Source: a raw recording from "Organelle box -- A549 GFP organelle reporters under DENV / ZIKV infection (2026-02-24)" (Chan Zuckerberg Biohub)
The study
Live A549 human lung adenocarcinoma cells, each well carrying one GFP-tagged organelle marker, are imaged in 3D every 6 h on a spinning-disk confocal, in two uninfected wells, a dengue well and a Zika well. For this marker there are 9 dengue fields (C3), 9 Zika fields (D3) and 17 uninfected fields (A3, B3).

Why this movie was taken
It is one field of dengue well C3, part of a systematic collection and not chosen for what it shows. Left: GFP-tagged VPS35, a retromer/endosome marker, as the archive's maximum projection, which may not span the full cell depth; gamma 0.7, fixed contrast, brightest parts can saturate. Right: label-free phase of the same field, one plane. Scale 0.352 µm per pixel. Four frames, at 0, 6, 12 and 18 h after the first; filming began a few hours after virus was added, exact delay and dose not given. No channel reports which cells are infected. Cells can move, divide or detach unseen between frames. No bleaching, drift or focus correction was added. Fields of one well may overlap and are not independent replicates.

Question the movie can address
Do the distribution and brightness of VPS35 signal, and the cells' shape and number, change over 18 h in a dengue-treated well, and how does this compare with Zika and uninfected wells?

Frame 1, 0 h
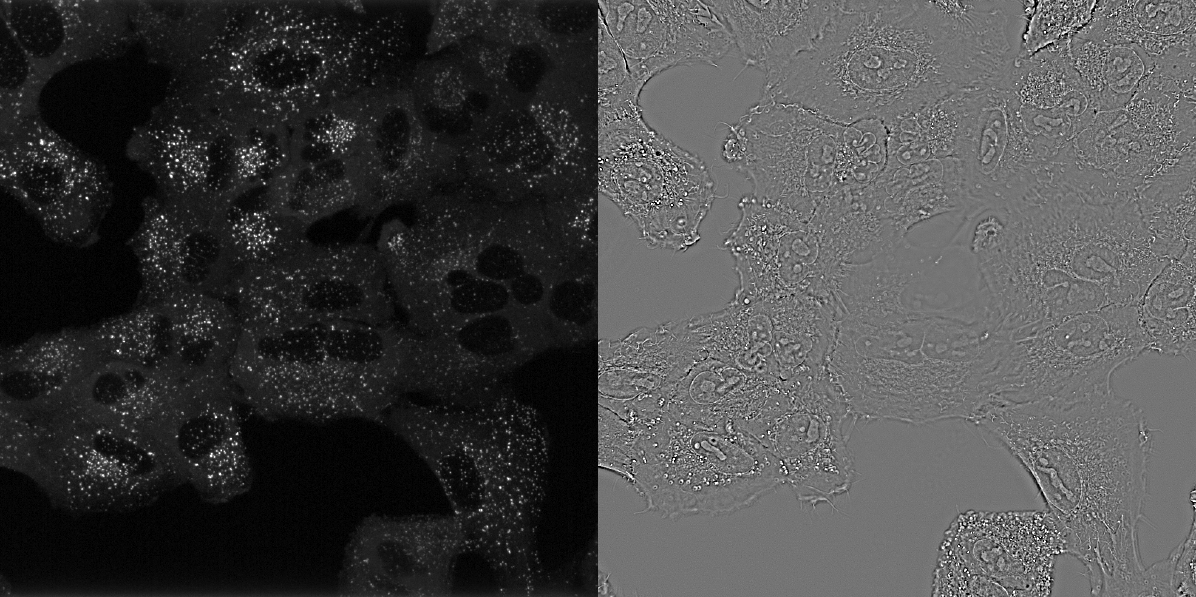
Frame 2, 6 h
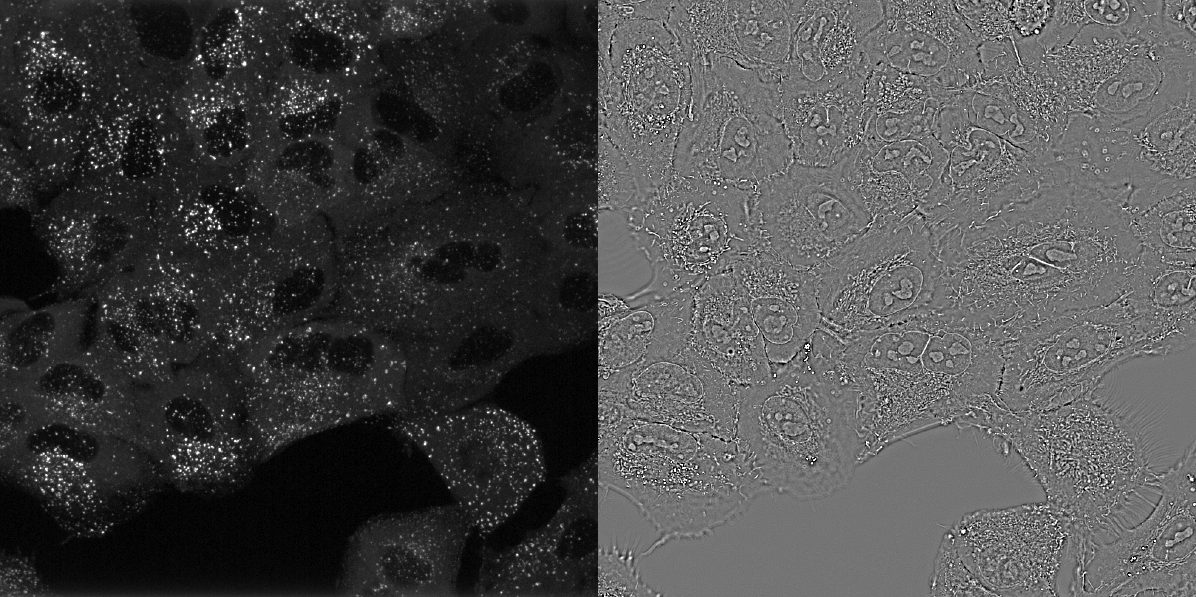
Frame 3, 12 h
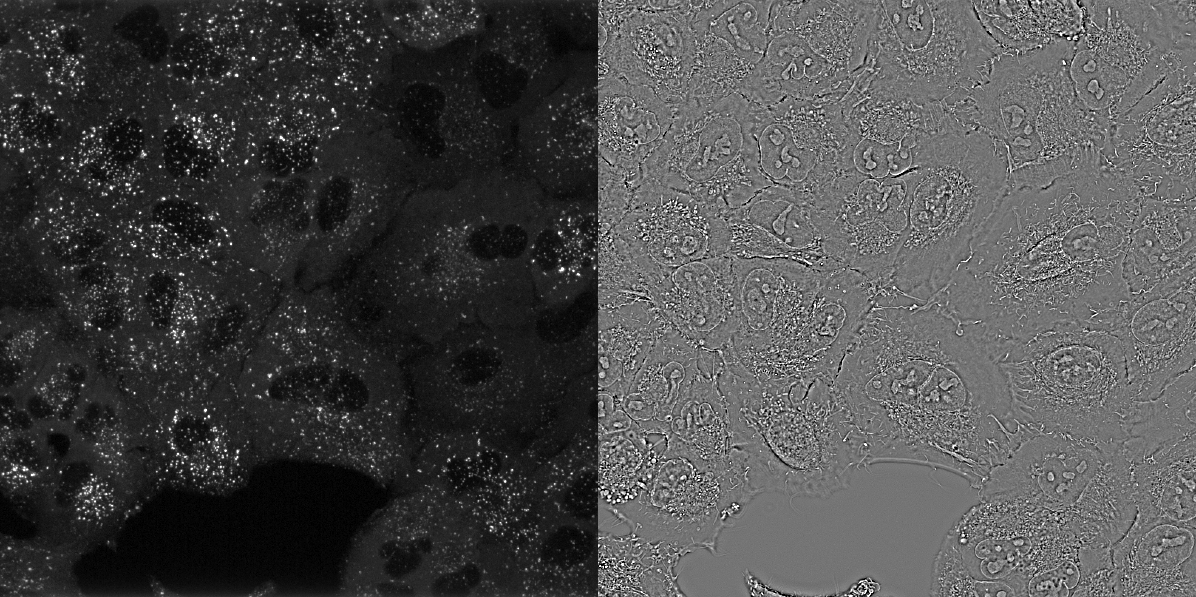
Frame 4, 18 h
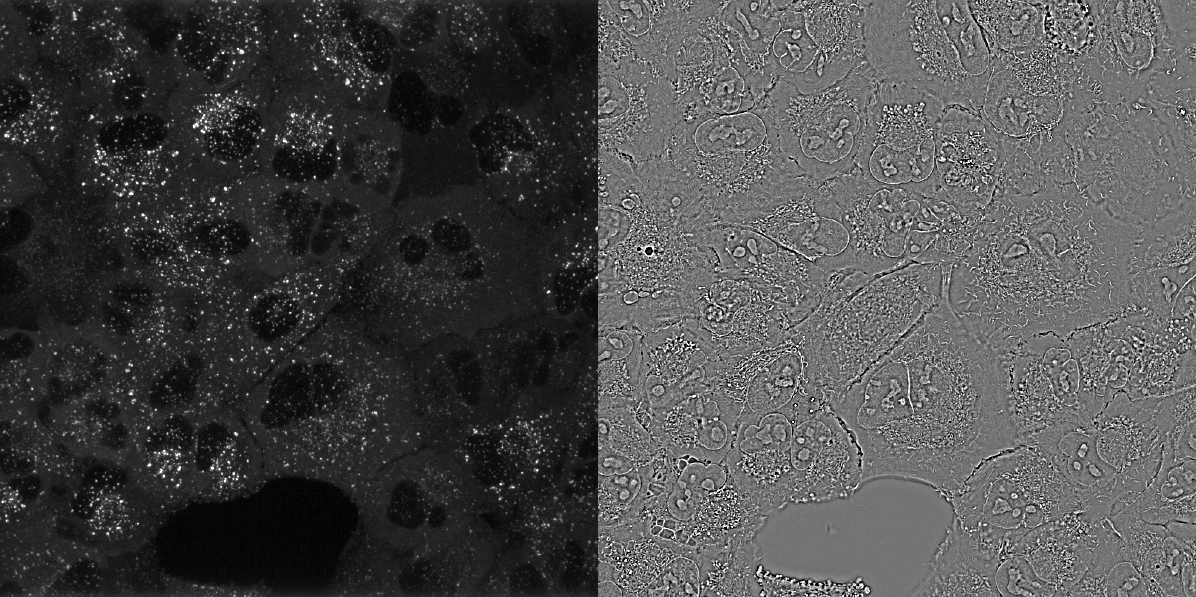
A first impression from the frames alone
Nuclei increasingly bend around a granular mass that collects VPS35 endosomes. The frames show more nuclei indented or lobed at 12 and 18 h than at 0 h, with a finely granular mass and VPS35 puncta in the concavity. Dengue is known to concentrate rearranged ER near the nucleus, which could displace endosomes and dent the nucleus; that link is inference. Crowding, Golgi and centrosome packing, or the irregular nuclei common in A549 cells could do the same. By-eye scoring in the notes found more lobing in dengue than uninfected fields, but an automatic outline measure did not agree consistently.

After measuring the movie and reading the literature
Dengue-treated cells: more nuclei dented by grainy mass
At 18 hours, 30 of 92 nuclei scored in three fields of one dengue-treated well were dented or lobed, 11 of them around a compact grainy mass, against 2 and 0 of 55 in two uninfected fields; similar dents are already described next to Zika virus factories, and the cause here is untested because no channel shows which cells are infected.

What is missing comes first. No channel marks infected cells, so the viral cause cannot be tested here. No nucleus was followed in time, and my one automatic shape measure failed to separate conditions because its outlines were wrong.

What is seen: in the main movie at 12 and 18 h, nuclei are notched, crescent-shaped or lobed round a finely granular mass. The label-free panel shows the nuclear membrane itself bending. Lobed nuclei with endosome clusters also exist at 0 h, so the claim rests on frequency.

I scored shuffled, rotated tiles from three dengue, one Zika and two uninfected fields. In GFP, notched or lobed nuclei went from 17/78 to 54/122 in dengue, 6/24 to 14/35 in Zika and 10/40 to 15/68 in uninfected. In phase at 18 h the counts were 30/92, 7/25 and 2/55, with 11, 0 and 0 cupping a dome-shaped mass. Every dengue field exceeded both uninfected fields at 18 h in both scores.

Against this: one uninfected field rose too (3/22 to 10/37). In crowded tiles the dengue rise shrinks (13/39 to 47/105, against 14/49 uninfected at 18 h), and Zika does not rise (5/10 to 10/22). The phase score missed a dome-like dent visible in an uninfected cell, and DENV_0 gave only 3/24. I had seen the fields before scoring, and one well is one replicate.

Could the rendering produce it? The GFP maximum projection lays puncta over nuclei and can carve false notches; single-plane phase can miss dents; tiles cut nuclei at their edges. These act in all conditions, and phase excludes projection for the zoomed nuclei in which the bent membrane is visible, but they make the absolute counts soft.

The endosome half is not specific to dengue: VPS35 puncta gather beside nuclei in uninfected cells and at 0 h, and their asymmetry did not rise in dengue (0.22-0.23 vs 0.24 uninfected at 18 h). Probably they hold their usual centrosome-Golgi pole (inference).

The likeliest cause, about 0.5, is a replication mass of rearranged ER. The nearest paper opened, PMC8699624, reports a bean-shaped nucleus beside the Zika viroplasm in astrocytoma cells, and similar dengue viroplasms at 48 h. That Zika showed no domes here counts against it. In A549, Zika and West Nile replication vesicles cluster on one side of the nucleus (PMC13288479). The rest goes to well differences, crowding and Golgi packing.

The record has no paper. What remains new is the live, label-free view in A549: a new case of a known kind. dsRNA, ER and lamin labels in replicate wells, scored by a naive observer, would settle it.

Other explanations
1. Well or reporter-population difference plus baseline A549 irregularity, about 0.25. For: one dengue well; lobed nuclei at 0 h. Against: 0 h fractions match (17/78 vs 10/40).
2. Crowding, about 0.1. For: cover rises everywhere; restricting to crowded tiles shrinks the dengue rise to 13/39 to 47/105 and removes the Zika rise. Against: crowded uninfected tiles are lower at 18 h (14/49).
3. Ordinary Golgi/centrosome packing, about 0.1 as the whole cause. For: puncta and granules cluster beside dented nuclei in uninfected cells. Against: does not explain the excess. It probably explains the VPS35 clustering.
4. Projection artefact, puncta overlying the nucleus carve false notches: affects GFP scores and wrecked the segmentation, but phase shows the membrane indented; under 0.05 as the whole cause.
5. Scorer bias: not excluded; fields were seen before scoring and no independent measure confirmed the counts.

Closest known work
Nearest, opened: PMC8699624. In Zika-infected SNB19 cells the ER condenses into a toroidal or spherical viroplasm beside the nucleus, and 'the nucleus is typically distorted into a concave bean-like shape'; the centrosome and Golgi sit in or on it; DENV-2 forms similar viroplasms, mature at 48 h. Same: concave nucleus beside a compact perinuclear mass. Differs: astrocytoma cells with viral and ER markers; bean shape stated for Zika. The text cites its Fig. 1 for this. Left as new: the look of it in live, label-free A549 in a dengue-treated well, the multi-lobed nuclei, and VPS35 staying at its usual pole.
PMC13288479 (opened): WNV and Zika replication vesicles cluster on one side of the nucleus at the MTOC in A549 (WNV ~16% of cells at 16 h, ~65% at 24 h). Same cell line and place; no match for nuclear dent terms.
PMC10754076 (opened; abstract): ER concentrated in perinuclear main replication compartments; no match for nuclear deformation words.
PMC10766649 (opened): SUN2 in flavivirus replication; no match on nuclear shape.
Not opened, search abstracts only: PMC13517270, PMC7708840, PMC12968617 (Zika compartment beside the nucleus, central ER matrix, vimentin cage). A VPS35 + flavivirus search found nothing relevant.

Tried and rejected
Solidity of GFP nuclear holes, two settings: no consistent separation (one uninfected field rose as much as dengue, Zika fell); the outlines were visibly corrupted even on plainly lobed nuclei, so not evidence of absence. VPS35 polarity round the nucleus (median resultant length, 0 to 18 h): main 0.21 to 0.22, DENV_3 0.25 to 0.23, DENV_0 0.30 to 0.23, ZIKV_5 0.21 to 0.21, uninfected2_1 0.31 to 0.24, uninfected1_3 0.21 to 0.24: no dengue-specific gathering; same imperfect outlines and no positive control, so a modest effect could be missed. A sixth decoded folder (other8) was listed in /data; I did not open or use it, as it was outside the five allowed movies.

